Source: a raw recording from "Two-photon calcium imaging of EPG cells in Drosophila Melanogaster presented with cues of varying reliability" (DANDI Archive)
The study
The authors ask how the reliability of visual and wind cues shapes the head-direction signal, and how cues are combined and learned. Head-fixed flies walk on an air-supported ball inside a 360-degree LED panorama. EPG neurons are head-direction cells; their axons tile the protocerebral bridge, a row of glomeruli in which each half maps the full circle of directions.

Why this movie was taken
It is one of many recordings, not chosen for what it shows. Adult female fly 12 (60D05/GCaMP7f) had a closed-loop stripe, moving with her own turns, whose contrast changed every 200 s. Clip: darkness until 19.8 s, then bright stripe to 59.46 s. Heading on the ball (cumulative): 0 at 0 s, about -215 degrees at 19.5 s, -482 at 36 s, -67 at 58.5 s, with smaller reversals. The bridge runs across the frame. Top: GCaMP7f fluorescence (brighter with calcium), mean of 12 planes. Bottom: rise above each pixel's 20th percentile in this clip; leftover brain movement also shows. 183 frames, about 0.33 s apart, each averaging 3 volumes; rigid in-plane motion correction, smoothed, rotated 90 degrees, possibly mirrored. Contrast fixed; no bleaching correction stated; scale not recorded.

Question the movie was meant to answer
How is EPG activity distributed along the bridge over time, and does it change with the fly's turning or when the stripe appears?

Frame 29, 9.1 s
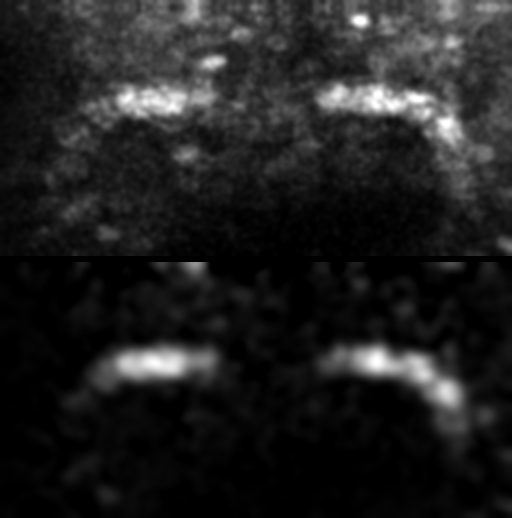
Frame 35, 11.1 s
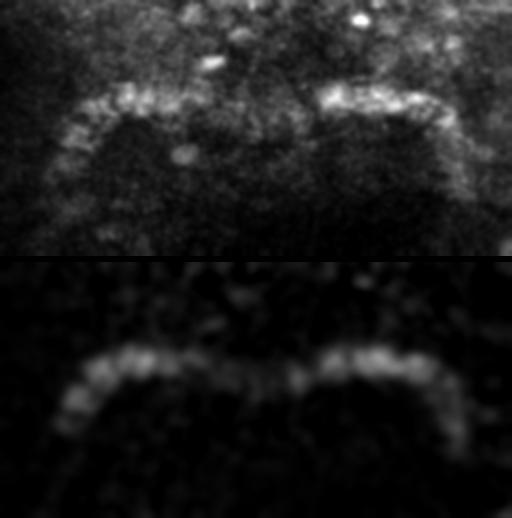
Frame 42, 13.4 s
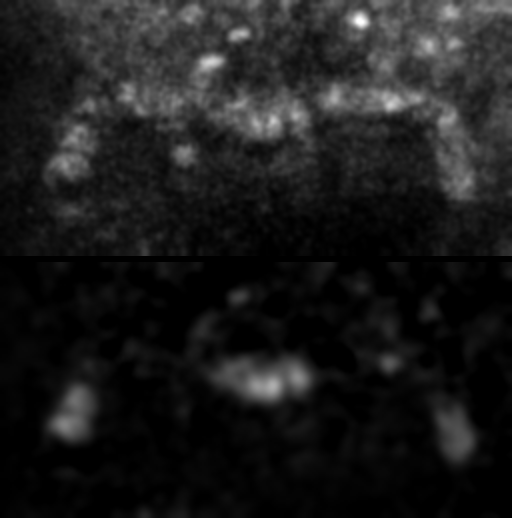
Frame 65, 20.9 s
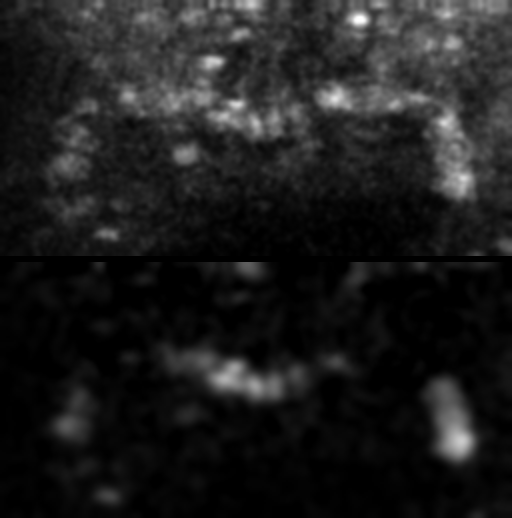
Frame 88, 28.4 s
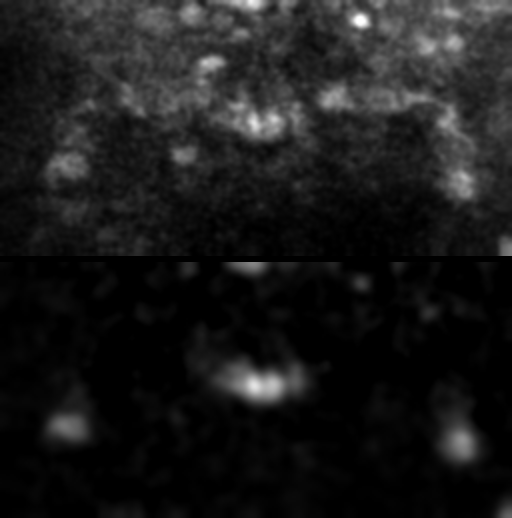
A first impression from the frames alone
In darkness the bump briefly held the same heading offset that the stripe later imposed, then lost it at 11-13 s. Seen: when her heading matches, the bump occupies nearly the same glomeruli in the two conditions. At 9.1 s (heading about -158 degrees) it resembles 46.4 s (about -167). At 10.1 s (between -158 and -89) it resembles 51.0 s (about -121). At 8.5 s it resembles 52.6 s (about -68), and the dim bump at 4.2 s (about -46) resembles 59.5 s. At 0.0 s and 4.9 s, and after the relocation at 13.4 s, it does not match (at 13.4 s by roughly 150 degrees). Inference: the change after stripe onset may be a return to a stored visual map that the dark network could still visit, not a newly chosen offset. Dim residual visual cues in the nominal darkness, or a chance match during drift, are alternatives; the matches at 8.5-10.8 s are one continuous episode and so count as one coincidence, not several. Established: most flies recover a stored offset when a cue returns (PMC12724720, as cited in the notes).

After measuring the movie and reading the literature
Drifting compass briefly passes its later setting
In darkness one fly's internal compass slid through almost every possible alignment with its heading and, once, for a few seconds, passed the alignment the stripe later imposed; this single event cannot be told apart from chance.

The test this claim most needs, comparison with the same fly's earlier and later bright blocks and its whole dark block, cannot be run on this clip. What follows is one episode in one dark stretch of one fly.

EPG neurons carry a bump of activity whose position should keep a constant offset from heading. A visible landmark pins it; in darkness self-motion alone moves the bump and errors build up. The first reader saw that in darkness the bump briefly lay where the stripe later placed it, and proposed a visit to a stored visual map.

The match is there. With the stripe the offset is tight (R 0.92, SD 23 degrees). Between 9.1 and 11.4 s in darkness it lies within about 31 degrees of that value, and the named frame pairs correlate at 0.80-0.91. The bump then spreads, almost loses direction at 11.8 s, and re-forms about 130 degrees away.

'Held the same offset' is too strong. Over 19.8 s the offset slid at about -17 degrees per second on average, covering 347 degrees. Such a sweep passes almost any alignment. It also paused as steadily at about -132 degrees; whether that alignment has any meaning is unknown.

Chance tests are mixed. Time-shifted heading (p = 0.38-0.73) and random walks (p = 0.24-0.31 at zero lag) show no excess, and neither does decoding of the raw panel. The time-shift test does detect the bright block. Against my reading, when heading is lagged by 0.3-0.6 s, which includes the lags that best fit the bright block, the dark offset dwells near the stripe's value more than at 93-99% of other values, in narrow windows only; the longest run then reaches 6.2 s (p = 0.06-0.07).

Other movies neither repeat nor exclude it. Fly 9's compass stayed near its bright offset before the stripe appeared, but hardly drifted. Fly 11 carried its bright offset into darkness, departed in a fast spin, and lay near it again. Both fit a stored map, and both fit path integration.

Averaging and baseline subtraction should not create the match, which appears in both halves and in raw frames, but the amount of dwell depends on baseline, lag and window.

A fly preprint reports variable dark offsets and recall when the cue returns; in mice, drift in darkness tends back toward baseline. The source paper reports low accuracy in darkness. Most likely this is ordinary dark drift crossing one alignment, aided by brief correct integration; a weak pull toward a stored map remains possible and untested.

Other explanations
1. Stored visual map biasing the dark network (about 15%). FOR: offset slows near the later bright offset, with narrow-window excess once heading lag is corrected; flies 9 and 11 are near their bright offsets in darkness; flies store offsets (PMC12724720) and mouse drift reverts to baseline (PMC10060160). AGAINST: time-shift and walk tests not significant; raw-panel decode negative; equal plateau at -132 deg; offset about 150-180 deg away just before the stripe. Fly 9 could equally have its existing offset adopted by the stripe, and fly 11 carried its offset over from the preceding bright block.
2. Residual light or another cue in nominal darkness (about 5%). FOR: not measurable here. AGAINST: a usable fixed cue should hold the offset; Methods state panorama 0/15 and accuracy in darkness was low.
3. Coarse heading or weak-bump coincidence (about 5%). FOR: heading known only every 1.5 s; R 0.09-0.3 at 5-7 and 11-12.5 s; dwell depends on lag (15-31%) and on panel (26% bottom, 13% top). AGAINST: the 9.1-11.1 s match is visible in the raw frames and both halves, and persists at lags 0.3-0.6 s.

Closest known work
Nearest: PMC12724720 (opened, preprint, passages): fly EPG bump-ball offset is highly variable in darkness, and most flies regain the earlier bump-cue offset after 6 min of darkness. Left as new: only a possible visit to that offset during darkness, unproven here.
PMC10060160 (opened, passages): mouse thalamic head-direction cells drift in darkness, keep a gain 'memory trace' of the cue, and tend to rotate back toward baseline. The same idea in another species, with many trials.
PMC12321575 (opened, passages): same data set; low accuracy in darkness, fairly constant offset with the bright cue. Differs: no dark-to-bright offset matching found.
PMC5440168 (search hit only, not opened): fly angular velocity integration.

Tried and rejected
Opposite sign of bump against heading: no stable bright offset (R 0.20). Separate halves and PCA phase: same phase. Heading lags: dwell 15-31%, and lags of 0.3-0.6 s favour the stored-map reading in narrow windows; this corrects my first version, which called every null negative. High-R frames only (R > 0.35): 20% dwell, 39% of targets as good. Fly 9 (time-shift p = 0, scan 2-11%, taking the bright offset from 36 s on) and fly 11 after 36 s (time-shift p = 0, scan 8-12%, run p = 0.01) are positive, but reflect locking or continuity and do not separate a stored map from path integration. Block-resampled walks are approximate, and windows and lags were not corrected for multiple testing.

Processing: 12-plane averaging and 3-volume averaging could blur a weak double bump at 11-12.5 s but should not create a matching phase in both halves. The 20th-percentile baseline could shift phase of weak bumps: mean-subtracted or z-scored raw panel agrees with the bottom-panel phase at R 0.96 but lowers dark dwell, so the dwell estimate depends on baseline. Choosing a 60 s excerpt with only 20 s of darkness is the main limit.

